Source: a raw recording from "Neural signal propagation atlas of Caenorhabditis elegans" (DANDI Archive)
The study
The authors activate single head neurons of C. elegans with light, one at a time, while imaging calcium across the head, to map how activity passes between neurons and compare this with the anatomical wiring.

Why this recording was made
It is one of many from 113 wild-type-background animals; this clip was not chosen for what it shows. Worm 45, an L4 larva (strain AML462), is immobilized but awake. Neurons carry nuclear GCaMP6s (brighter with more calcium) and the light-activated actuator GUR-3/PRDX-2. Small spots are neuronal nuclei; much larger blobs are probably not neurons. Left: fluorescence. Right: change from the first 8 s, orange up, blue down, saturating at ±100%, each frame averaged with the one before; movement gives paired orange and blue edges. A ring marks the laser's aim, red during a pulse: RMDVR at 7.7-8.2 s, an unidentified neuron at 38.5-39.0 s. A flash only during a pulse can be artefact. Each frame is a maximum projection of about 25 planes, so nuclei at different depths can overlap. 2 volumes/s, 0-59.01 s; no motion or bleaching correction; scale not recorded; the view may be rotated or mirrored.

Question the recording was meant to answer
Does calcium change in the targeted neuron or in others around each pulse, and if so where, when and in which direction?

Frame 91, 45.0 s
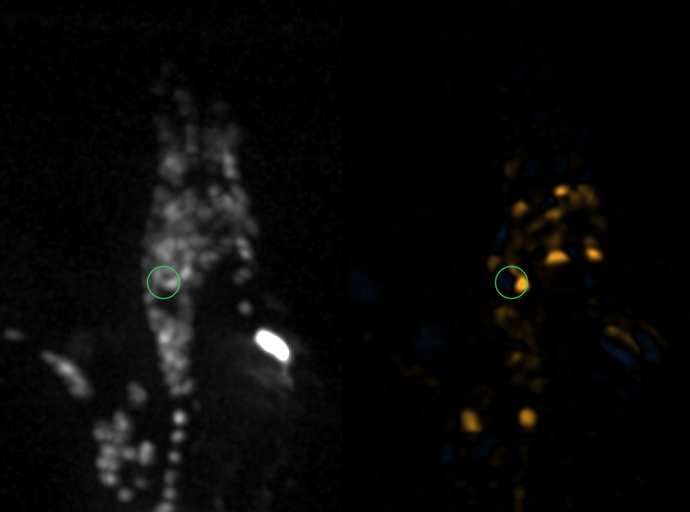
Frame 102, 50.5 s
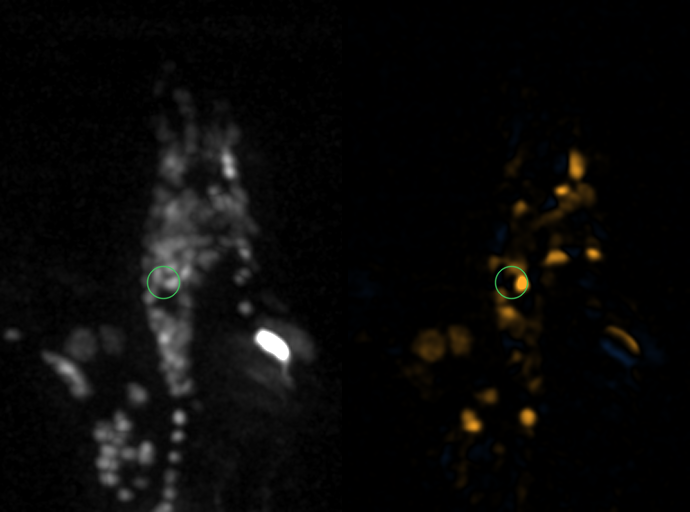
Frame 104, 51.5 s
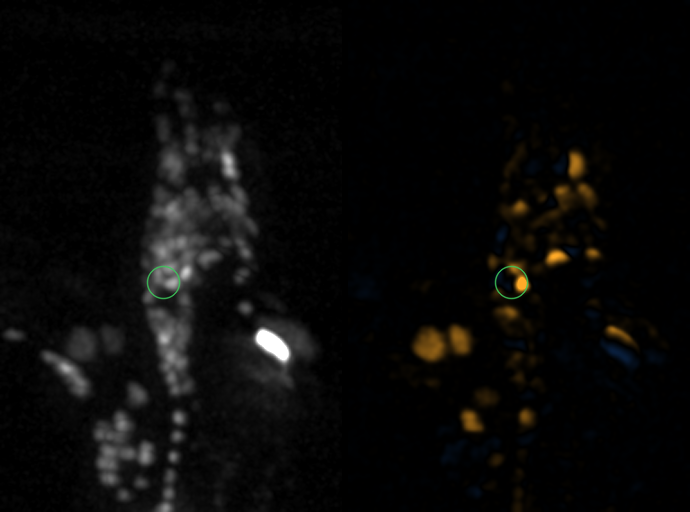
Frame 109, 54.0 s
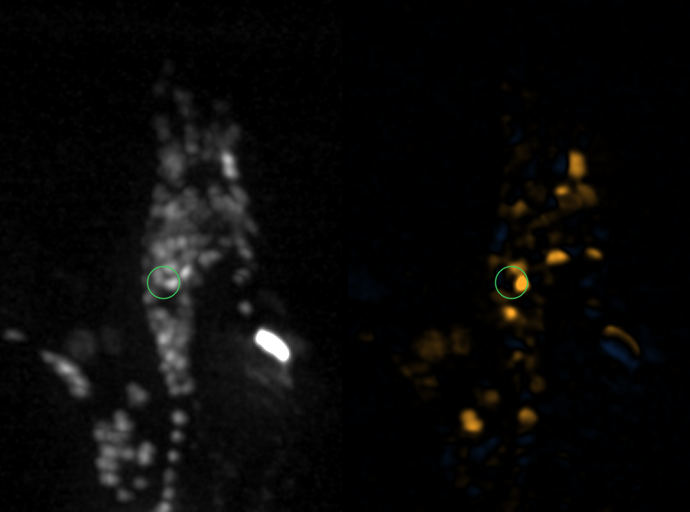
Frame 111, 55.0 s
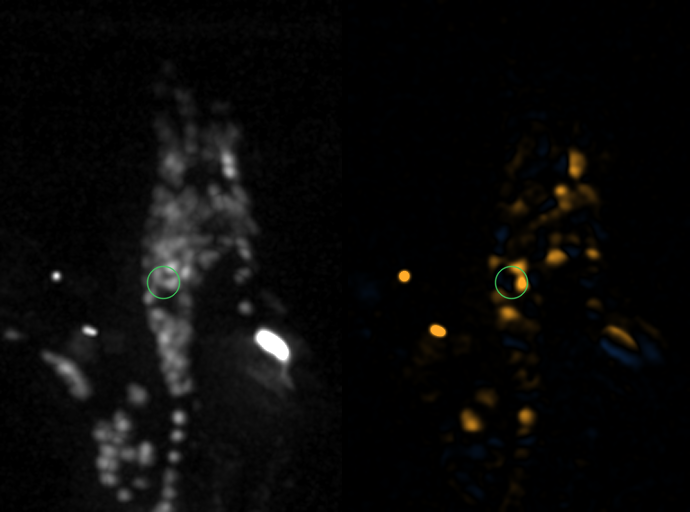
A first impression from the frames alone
A neuron inside the illuminated spot rises steeply only about 2-4 s after the light and holds for over 14 s. Seen: the pulse brightening, strongest on this inner side, is gone by 39.5 s. A signal appears at about 41-42 s, is clear at 43.5 s, is very strong at 45.0 s, and remains so to 59 s. That delay excludes a laser flash. It overlaps where the flash was strongest, so the illuminated neuron itself may respond late. Inference: slow build-up of light-generated peroxide acting on GUR-3, regenerative depolarization, rebound from inhibition, or recruitment of a neighbour by the ongoing state. My notes recall a similar flash followed by a rise about 3 s later in a targeted AIMR of this dataset, so a late actuator response deserves a systematic look.

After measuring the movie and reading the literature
A lit worm neuron's spot brightens seconds late
After a half-second light pulse aimed at one worm neuron, calcium at the lit spot stayed at rest for about two seconds and then more than tripled, and a similar late rise followed 4 or 5 of 10 pulses in other worms, but which nucleus rose and why is untested.

Two tests the claim needs could not be run: resolving in depth which nucleus rose, and repeating the pulse in animals without the light-activated actuator. What follows is about timing and place, not mechanism.

Seen in one event: the lit spot brightened during the pulse and fell back to its resting level. Calcium signal crept up from 41.0 s, two seconds after the light ended, then climbed steeply from 43.5 s to more than three times baseline and stayed high to the end. Both panels show it, and tissue movement was under half a display pixel. It was the largest step in the clip.

The pulse probably caused it. With one criterion applied to all movies (quiet at 1.5-2 s, a rise at 4-6.5 s), 6 of 12 target discs qualified, where same-time tissue predicts 0.27 and the same places at other times predict none. I set the criterion after seeing this case; without it, 5 of 11 qualify. M4 is marginal and rose by 1.5 s at its best pixel, leaving 4 clear cases among 10 pulses in the other movies (AIMR, AVEL, ADER, one unidentified). Against a general rule, 6 of 12 did not qualify: RIML and one unidentified target moved within 1-2 s, RIVR was weak, two did not respond, and RMDVR in this worm merged with the network wave.

Whether the targeted neuron itself was late is less certain. The flash and the rise overlap, but their centres differ by about 5 display pixels. At the pixel that flashed most, the rise was only 79% and became sustained 4.5 s after the pulse frame, against 170% at the late peak. In another worm the nucleus touching the brightest-flashing one clearly rose more. A neighbour remains a real rival, about 30%.

Processing: timing cannot come from the projection or averaging, because the left panel is not frame-averaged and the gap spans at least three frames. Place can: a maximum projection merges nuclei at different depths and hides a dim riser beneath a brighter nucleus, so the apparent onset may be late. The drawn ring also hides part of the site, and the clip ends before the rise does.

The nearest paper opened is the source paper, which names the autoresponse and its variability and measures kernels from it; the passages read give no latency. The TWISP passages give none either. Native light responses vary in speed between cells, but I2, which uses GUR-3 and PRDX-2, is fast, so slow chemistry is only one possible cause. What is left as new is a modest timing measurement in a small sample.

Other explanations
(1) An adjacent or overlapping nucleus, driven synaptically or by spill-over: about 30%. For: centroid offset, weaker rise at the flash pixel, rec_16073288 second target. Against: overlap of the maps, and the paper's reported 3D confinement of the spot. (2) Coincidental spontaneous or ongoing activity: about 15%. For: long wave after pulse 1 and further steps at 47 and 51-53 s. Against: delayed doublings touch 1.3% of tissue discs over the clip, about 2% in that block (ring pixels masked); 6 of 12 against 0.27 expected. (3) Rebound from inhibition: <5%; dip -1.1 against SD 2.4, not measurable. AIMR in rec_16073240 did dip (-5.2, SD 3.1), so rebound is not excluded there. (4) Laser flash, motion, display: <2%.

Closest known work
Nearest: PMC10632145 (opened, passages): same data, autoresponse concept; what is left is a measured delay in 6 of 12 sampled pulses, not found stated there. PMC11228852, TWISP (opened, passages): same strain and 0.5 s 850 nm pulses, AIYL response shown in Fig. 8; searches for delay, latency and kinetics found no figure for lag. PMC9521893 (opened, passages): native light response 'quasi instantaneous' in I2 (needs PRDX-2 and GUR-3), slower in PHA and ASH; related chemistry, but continuous blue light on endogenous receptors, and the fast I2 response argues against a necessary multi-second lag of GUR-3. PMC6401061 (abstract only): all-or-none depolarisation in ASEL.

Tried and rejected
Laser flash, motion, display artefact (rejected). A universal fixed lag (rejected: 6 of 12 pulses fail the delayed criterion; RIML and one unidentified target move within 1-2 s). Rebound (no measurable dip here). My first latency table chose the pixel by the late rise, which favours late risers; repeated with the pixel chosen by the flash, the delay remains but onsets move to 3.0-8.5 s where found and amplitudes fall. My first enrichment test (8 of 12 in the top 5%) counted any rise at 4-6.5 s, prompt or late, and entered printed zeros as 0.0005; replaced by a check. RMDVR in this worm rises 6-7 s after its pulse, and 12.5% of tissue discs met the delayed criterion then, so it cannot be told from the network wave. Literature searches gave no direct match.

